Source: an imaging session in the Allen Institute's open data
# One flash, three beats: inhibition in the visual cortex of a mouse holding still

A familiar picture appears for a quarter of a second and is replaced by grey. In the mouse described here, the inhibitory neurons of primary visual cortex answered that one flash, on average, three times: about 90, 290 and 560 ms after it began. The last beat came when the screen had been blank for 300 ms, and seems to be timed from the picture's removal. It recruited most of the cells, and for many near the cortical surface it was the main response.

This ringing belonged to stillness. It was present while the mouse waited for a chance to earn water, and it continued after the mouse gave up the task. Walking removed it, and so did collecting a reward. The same picture could therefore produce either a train of inhibitory pulses at about 4 Hz or one long wave of inhibitory activity, depending on what the body was doing.

## The cells and the task

Cortical inhibitory neurons release GABA and divide their work by target. Parvalbumin (PV) cells mainly inhibit the cell bodies of excitatory neurons, somatostatin (SST) cells inhibit their dendrites, and VIP cells mainly inhibit other inhibitory cells. Layer 1, at the surface, holds further types, including neurogliaform cells, which inhibit the tips of dendrites.

In this adult female mouse, inhibitory neurons of all classes were targeted with the fast calcium indicator jGCaMP8s. The label does not distinguish the classes, so every subtype named below is a guess. A two-photon microscope recorded a column 400 µm wide at eight depths, about 11 times a second. The depths ran from 44 µm, in layer 1, to 316 µm, near the bottom of layer 2/3. The account rests on 445 cell bodies, leaving out dim or unstable cells and cells seen twice. Activity is given as ΔF/F, the percentage change from a cell's baseline fluorescence.

The mouse was at the last stage of training on a change-detection task with eight familiar photographs. One image flashed for 250 ms every 750 ms, and licking when it changed to another earned water. No flashes were omitted. Five minutes of grey screen came before and after the hour-long task, and a 30-second film, shown ten times, closed the session.

For about 40 minutes the mouse worked. It detected 103 of 116 changes, typically in 380 ms, though it also licked at 18% of comparable unchanged flashes. Then it quit, presumably sated, and answered none of the last 108 changes. In this late period it alternated between long rests and slow walks on its wheel, at around 4 cm/s. The session thus separates two things that usually go together: doing the task and moving.

## The inhibitory network rings after a flash

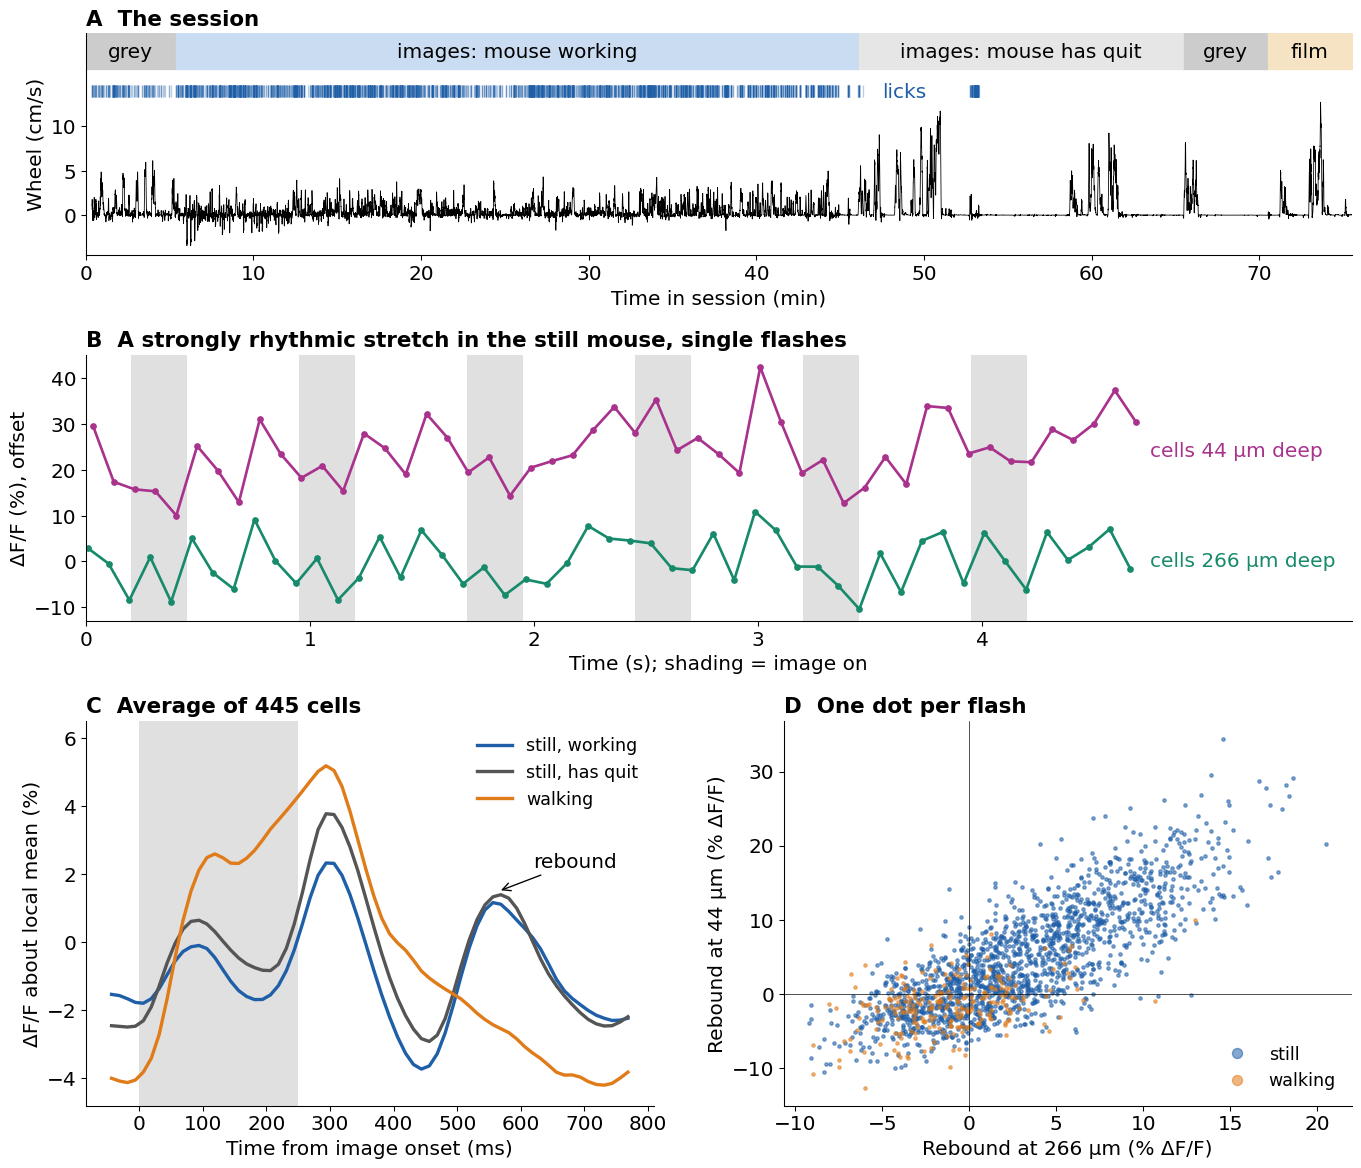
In the still mouse, the population's three peaks were separated by troughs near 200 and 450 ms (panels B and C). The first peak follows the image's arrival, and the second may partly be a response to its removal. Nothing on the screen coincides with the third. I call it the rebound, and measure it as the rise from 450 to 570 ms.

Over 1,698 flashes in stillness, the rebound averaged 3.0% ΔF/F and was reliable in 357 of the 445 cells. Single-flash measurements blur so brief an event; in the finely timed average of panel C it exceeds 4%. All eight images evoked it, with sizes from 1.9% to 4.6%, and it peaked between about 545 and 580 ms for every one.

It was missing on about three flashes in ten, and the column varied as a unit. Cells at 44 µm and cells at 266 µm agreed on the size of each rebound with a correlation of 0.80, even among showings of the same image (panel D). Against the neighbouring flash, the correlation was near zero.

Movement of the brain is an unlikely source. It should brighten some cells and dim others, yet 431 cells brightened in raw fluorescence and only three dimmed. The surrounding mesh of inhibitory axons and dendrites, the neuropil, also rebounded, so some of each cell's signal may be borrowed. With that surround subtracted at full strength, 270 cells still showed a rebound.

The rhythm needed the flashes. Shared fluctuations at 3–5 Hz had about eight times more power during flashes than while the mouse sat equally still before a grey screen, when no rhythm stood out.

The rebound appears to take its timing from the end of the picture. About 100 flashes in stillness happened to last 17 ms less or more than usual. The rebound came roughly 20 ms earlier after the short ones and 10–15 ms later after the long ones.

Familiar stimuli are known to evoke oscillations near 5 Hz in mouse visual cortex, which Gao and colleagues attributed to recurrent cortical connections (Journal of Neuroscience, 2021). A 3–5 Hz rhythm has also been tied to the loop between cortex and thalamus (Nestvogel and McCormick, Neuron, 2022). Probably the image's removal kicks one of these circuits, which falls quiet and then returns a volley to the whole column. The next image arrives too soon to show whether this is a true oscillation or a single delayed response.

## Walking stops the ringing, but quitting does not

One might expect a slow, synchronous rhythm to mark an animal that has stopped paying attention. It did not. The rebound measured 3.5% while the mouse was working and 2.6% after it had quit. Nor did it seem to hinder seeing: the mouse detected 90% of changes that followed a large rebound and 89% of those that followed a small one. With only 13 misses, a small cost could have gone unnoticed, but licks were if anything faster after a large rebound, by about 30 ms.

Walking transformed the response (panel C above). The trough during the image filled in, and the late-session response to a repeated image grew from 1.9% to 6.7%. Activity then declined smoothly through the gap, falling about 1.5% over the interval in which it would otherwise rise. Only 15 cells kept a reliable rebound, although the fewer walking flashes, 250, make this count less sensitive.

In the working mouse, the rebound was back within about a second of the wheel stopping. In the late period, with its long walks, recovery took some 10 to 20 seconds. This lag suggests that the switch is an arousal state that outlasts the movement. Acetylcholine and noradrenaline, which are known to take thalamic neurons out of their bursting mode, are plausible agents. Neither was measured, and no pupil record was available.

Not every study finds such dependence on state. Einstein and colleagues (Journal of Neuroscience, 2017) found evoked 3–5 Hz oscillations about equally often at high and low arousal. In this mouse's inhibitory cells, even a slow walk was enough to remove the third beat.

## Superficial cells favour the gap, deep cells the image

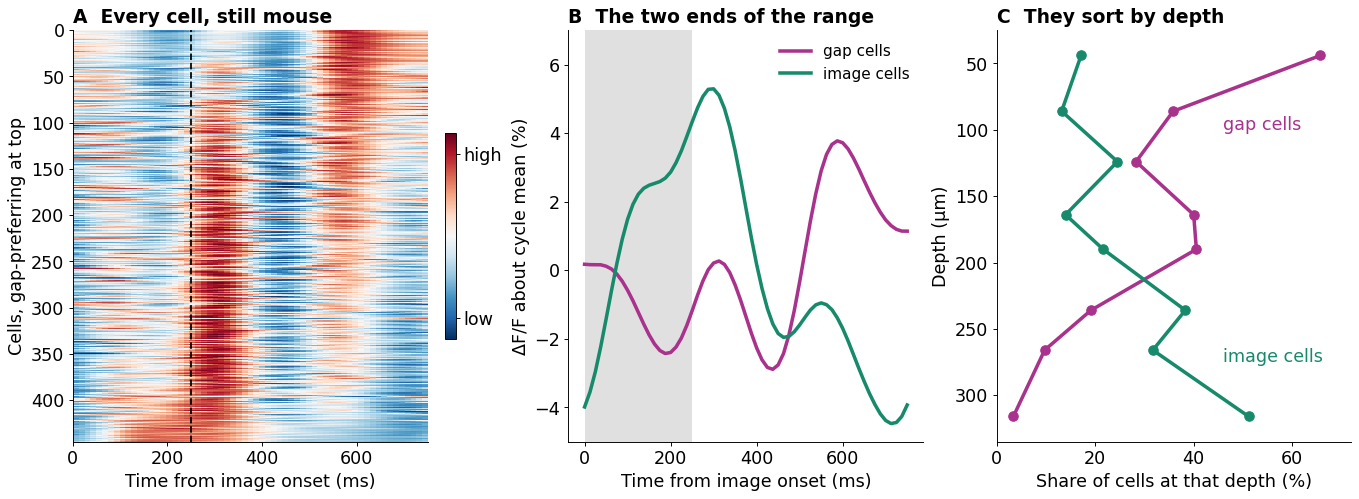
Cells shared the timing of the beats but weighted them differently (panel A). At one end of a continuous range, 130 "image cells" (29%) were reliably more active during and just after the picture than late in the gap. At the other end, 112 "gap cells" (25%) did the opposite. They dipped while the image was on and typically peaked at 590 ms (panel B). Each cell's preference was very stable, correlating at 0.99 between alternate minutes.

The two kinds were stacked in depth (panel C). Gap cells made up 66% of the few dozen cells at 44 µm, 28–41% between 86 and 190 µm, and 3% at 316 µm. Image cells rose from 17% at the top to 51% at the bottom. Contamination does not explain the superficial gap cells, because the neuropil on average favoured the image at every depth. It could inflate the count of deep image cells, which fell to a third of the deepest cells with all neuropil removed, though the gradient remained.

In the still mouse, then, the balance of inhibitory activity moves up and down the column once per flash: deep around the picture and superficial late in the blank. Image cells are probably PV and SST cells that pool the local excitatory response. Gap cells may be layer 1 and VIP cells, held down by those neighbours during the image and released when the rebound arrives. If so, different inhibitory classes would dominate at different moments of each cycle.

VIP cells in this task are known to ramp up between familiar images, peaking as the next one arrives (Garrett and colleagues, eLife, 2020). Most gap cells here did something else. They jumped at the rebound and then declined, and only three of the 112 were still reliably rising in the last 150 ms of the gap. Their preference for the gap also reversed during walking. Activity between images therefore need not be anticipation of the next image; much of it here looks like an echo of the last.

Some role for expectation remains possible. The gap cells' preference was twice as large in the working mouse as after it quit, 5.3% against 2.7%. However, image cells shifted in the same direction, and the two periods also differ in thirst and elapsed time.

## Inhibitory cells register changes that the mouse ignores

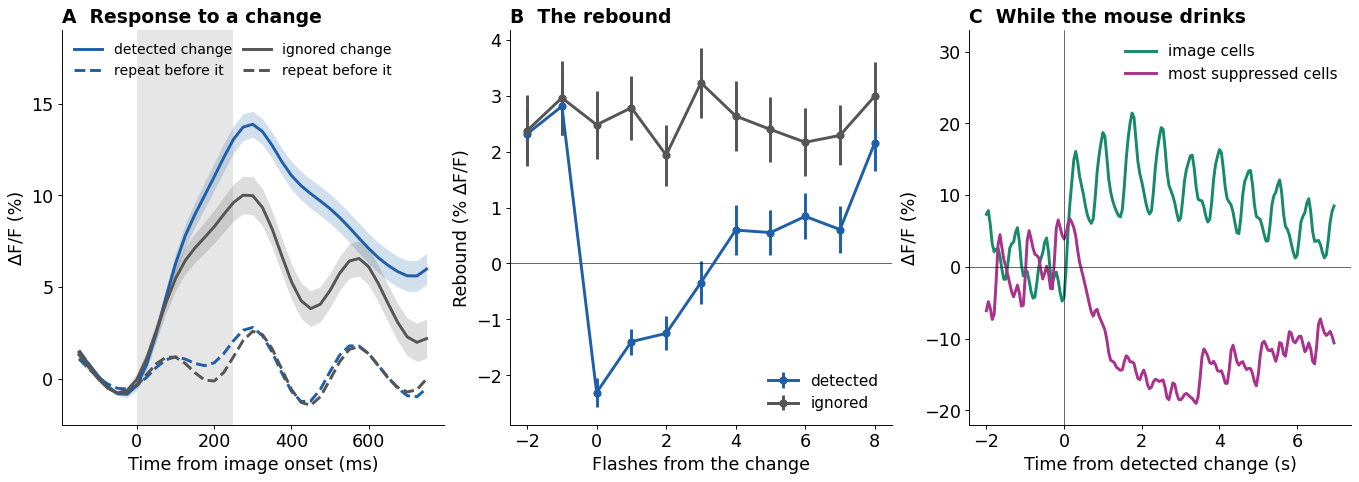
A changed image drove the population far harder than a repeated one (panel A). Across 107 detected changes, including a few warm-up trials, the response averaged 10.3%, against 1.7% for the preceding repeat. Across 70 changes that the resting mouse ignored after quitting, it was 8.2% against 1.2%. The same cells tended to carry the extra response in both cases, with a correlation of 0.72. In the resting mouse, one repetition removed nearly all of it: the second showing evoked only 1.8%.

Individual cells said little about which picture had appeared. Image identity explained 2% of the typical cell's flash-to-flash variation, and one picture was the favourite of 52% of cells. Together they were informative, especially at a change. On held-out trials, the population identified the changed image among eight 93% of the time in the working mouse and 91% after it quit, against about 43% for the preceding repeat.

When the mouse stopped responding, the visual evidence was therefore still present in these cells. The probable source of the change signal is adaptation. Inputs carrying the repeated picture weaken, a different picture arrives through rested ones, and inhibitory cells that pool many inputs report the difference. The somewhat larger response to detected changes could reflect engagement or preparation to lick.

## Collecting a reward splits the column

Detected and ignored changes differed most in their aftermath. An ignored change left the rebound intact, at 2.5%, so a strong visual response is not enough to stop the ringing. A detected change abolished it for four flashes, and it took about six seconds to recover (panel B above). Brief unrewarded licking abolished it too, but for only one flash.

Between 1.5 and 3.75 seconds after a detected change, 249 cells were more active than before it and 44 were less active (panel C). Image cells rose by 12% on average. The suppressed cells were a specific set: 39 of the 44 were gap cells, and 42 lay in the top 200 µm. They included 37% of the cells at 44 µm. As a group they fell by about 9%; the most clearly suppressed, picked on half the trials, fell by 16% on the other half. After ignored changes the population barely moved over the same interval.

Reward is known to activate many VIP cells across the cortex (Szadai and colleagues, eLife, 2022), which hints that these suppressed cells belong to another class. They need not encode reward at all. The mouse licked and shuffled the wheel as it drank, and unrewarded licking with similar shuffling lowered them by about 5%. Walking also suppressed 19 of the 44 and excited only four. My guess is that active behaviour both withdraws their rhythmic drive and strengthens inhibition onto them from deeper cells.

## Walking recruits deep cells and divides superficial ones

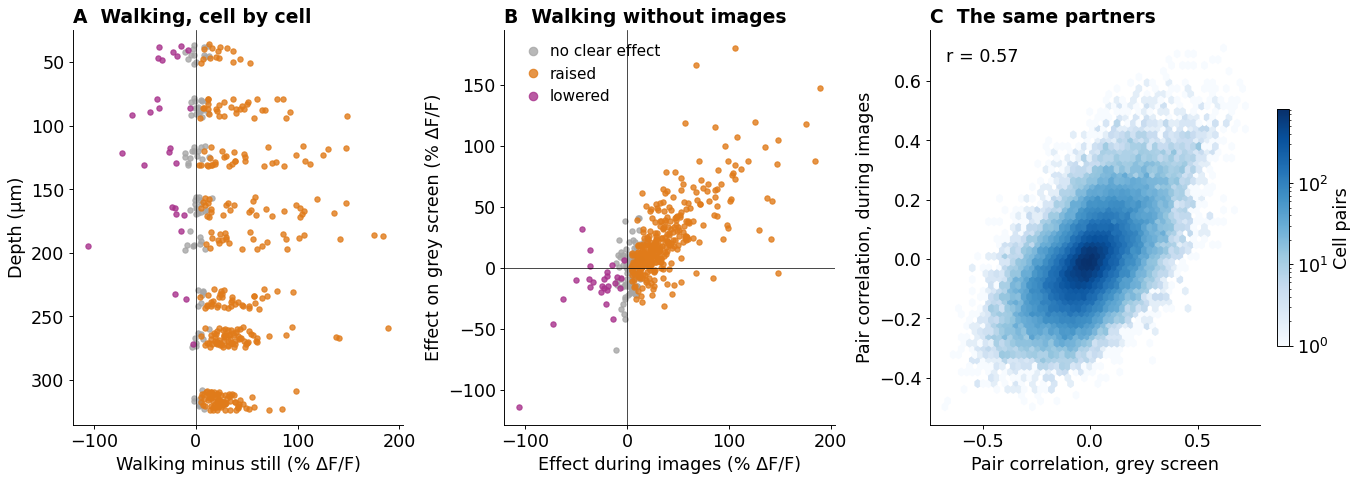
Walking had a larger effect on the typical cell than any repeated image. During the flashes it raised 330 cells (74%) and lowered 26 (6%). The median change was 22% ΔF/F, and 84 cells rose by more than 50%. Below 200 µm the direction was nearly uniform, with 88% of cells raised. At 44 µm only 43% were raised and 20% were lowered (panel A).

Cells largely kept their rank order when the mouse walked before a grey screen (panel B). The correlation was 0.72 for the single walk after the task and 0.70 for movements before it. The size of the effect depended on vision, however. Image cells gained a median 21% from walking during flashes but only 7% on grey. Of the 26 lowered cells, 21 also fell on grey, but only five fell during the film.

This agrees with reports that locomotion excites PV, SST and VIP cells during visual stimulation, and that its effects depend on visual context (Pakan and colleagues, eLife, 2016). Probably some cells receive a direct arousal input, while image cells inherit much of their increase from stronger visual excitation around them.

Almost no cell was blind. Given thousands of flashes, 443 cells showed some locking to the flash cycle, and 411 followed the film repeatably. That locking was often faint: the images predicted only 7% of the typical cell's activity. The fifth of cells with the smallest flash responses in stillness gained a median 56% from walking, against 12% for the fifth with the largest. Cells that seem unresponsive in a resting mouse can be among the strongest reporters of behavioural state.

## The grey screen keeps the partnerships and loses the beat

Inhibitory activity did not subside when the pictures stopped. With the mouse still, 66% of cells were more active on the final grey screen than in the last minutes of flashes. Lingering arousal could contribute, since the mouse walked as soon as the flashes ended and the cells that gained most tended to be those that walking excites. On the opening grey screen, any excess was too small to tell from slow drift. A stream of familiar images seems to organise inhibitory activity in time more than it adds to it.

Cells were less synchronous on grey. The average correlation between pairs was 0.14, compared with 0.28 for their fluctuations around the usual flash response. Yet they kept their partners (panel C above). Once the fluctuation common to all cells was set aside, the pattern of pairwise correlations on grey matched the pattern during flashes at 0.57, against 0.02 with cell identities shuffled.

These partnerships had little to do with pictures. They matched similarity of image preference at only 0.13. They also depended only modestly on distance, with correlations on grey falling from 0.17 for cells within 50 µm of each other horizontally to 0.11 beyond 300 µm. The cells most excited by walking stayed coupled even when the wheel was motionless. What spontaneous and evoked activity share is probably a set of standing groups, defined by cell class and common state inputs.

## How far this goes

This is one column in one mouse on one day, and stillness means only no wheel movement or licking. Calcium is an indirect measure of firing, and excitatory cells were not recorded, so the effect of these inhibitory pulses on their targets is inferred. Many cells slowly brightened or dimmed over the session, which makes comparisons within a flash cycle firmer than those between early and late periods. The session also cannot show whether training created the rhythm.

A longer gap would test the echo. The rebound should stay about 300 ms after the picture's removal, and a fourth beat would mark a true oscillation. An anticipatory signal should instead move, with experience, towards the time of the next image.

